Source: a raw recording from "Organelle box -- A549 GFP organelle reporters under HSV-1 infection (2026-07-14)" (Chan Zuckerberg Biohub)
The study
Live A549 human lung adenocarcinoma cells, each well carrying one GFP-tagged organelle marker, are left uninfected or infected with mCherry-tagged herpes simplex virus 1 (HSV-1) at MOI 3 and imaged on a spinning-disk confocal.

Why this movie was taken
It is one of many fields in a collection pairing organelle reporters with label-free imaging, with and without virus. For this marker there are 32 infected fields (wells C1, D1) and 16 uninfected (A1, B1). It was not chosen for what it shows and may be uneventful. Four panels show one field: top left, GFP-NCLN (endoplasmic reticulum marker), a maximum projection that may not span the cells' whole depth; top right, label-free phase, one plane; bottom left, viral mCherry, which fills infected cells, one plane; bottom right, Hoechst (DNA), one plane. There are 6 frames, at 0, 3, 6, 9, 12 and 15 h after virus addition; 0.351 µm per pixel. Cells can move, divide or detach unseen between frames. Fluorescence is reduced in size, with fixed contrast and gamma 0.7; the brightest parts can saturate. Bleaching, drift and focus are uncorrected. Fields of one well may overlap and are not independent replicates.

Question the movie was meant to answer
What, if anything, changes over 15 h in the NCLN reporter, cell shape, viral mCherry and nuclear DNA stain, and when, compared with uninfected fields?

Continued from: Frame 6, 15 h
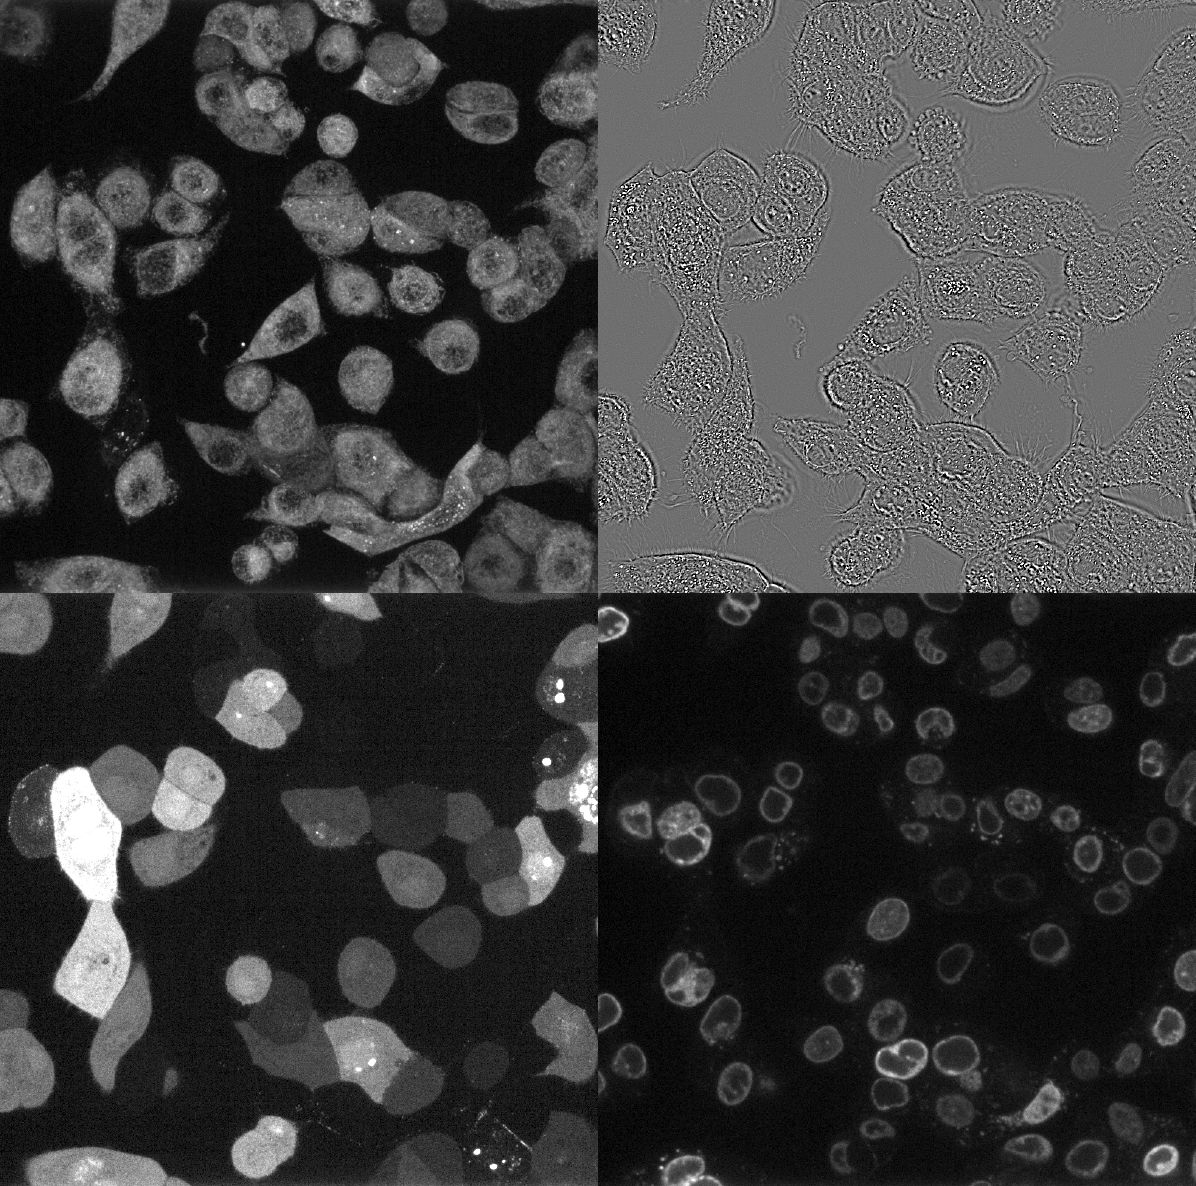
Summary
HSV-1 delivers its genome to the nucleus and, as known from other work, replicates in compartments that displace host chromatin (PMC6832731). Its envelope glycoproteins are made at the NCLN-marked ER. At 0 h these A549 cells formed a spread sheet with textured nuclei and no detectable mCherry. By 3 h three cells were faintly positive, with a fourth at the limit; cells beside the gaps were contracting, and some nuclei had Hoechst rims with dim centres. mCherry-positive cells then rose to about seventeen at 6 h, twenty-five at 9 h, nearly forty at 12 h and nearly fifty at 15 h, while early starters brightened, some to saturation.

Hollow nuclei rose to about a fifth at 9 h and over two-fifths at 15 h, probably because replication compartments enlarged. The sheet broke into rounded or angular cells, including mCherry-dark ones, and NCLN became compact or uneven around nuclei. A few neighbouring cells probably fused, while others kept borders. NCLN remained in strongly infected cells, most of which stayed attached at 15 h. Late starters could reflect slow primary infection or second-round spread.

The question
Viral expression is clear: mCherry is absent at 0 h, just detectable at 3 h and rises through 15 h; it stays absent in three uninfected fields. Nuclear change is also clear: hollowing begins by 3 h and grows through 15 h, while uninfected fields show it in at most 3% of nuclei at any time. Cell shape diverges from 3 h: NCLN-covered area falls about 40% by 15 h here, but rises by a quarter or more in uninfected fields, whose cells stay spread. Contraction is therefore associated with infection, although not in step with each cell's mCherry. NCLN shifts from broad to compact. Uninfected NCLN and Hoechst also dim in places, so bleaching, dye or focus effects contribute. Yet total NCLN falls to about 40% here and stays at 90% or more in uninfected fields, and Hoechst falls to about a third, against about 70% in two of them. Two other infected fields repeat the shape, nuclear and NCLN changes. Reporter loss is possible, but projection of thicker, rounded cells could produce part of the drop.

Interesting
1. Early positives favour the island and open edges. At 6 h positive nuclei lay a median of 21 µm from the gaps present at 0 h, against 42 µm for negative ones, and had slightly fewer neighbours; a second infected field showed the same trend. Exposed cells may offer better receptor access. Moderately sure of the pattern, unsure of the cause. Test: map onset against local density across wells, with receptor staining and a block on secondary spread.

2. Nuclei can hollow while mCherry is still faint or absent, as in the lower-cluster nucleus that was textured at 9 h and lobed and hollow at 12 h. Replication may precede bright reporter signal, and contraction of dark cells, absent from uninfected fields, could likewise be an early viral effect. Fairly sure of the sequence, less of the cause. Test: stain ICP4 and ICP8 with a viral polymerase inhibitor, imaging full stacks at short intervals.

3. Two bodies each hold one hollow and one textured nucleus from cells that began separate, and share even mCherry. Fusion is usually rare in HSV-1 infection (PMC5962101), so this may reflect the strain or cell line. Fairly confident; overlap in one plane is the alternative. Test: membrane-marked stacks at short intervals.

4. At 12–15 h several cells carry compact mCherry foci that roughly overlie hollow nuclei. They could be intranuclear accumulations, or lysosomal material above the nucleus. Low confidence. Test: confocal stacks with nucleolar, ICP8 and LAMP1 markers, plus unlabelled-virus controls.

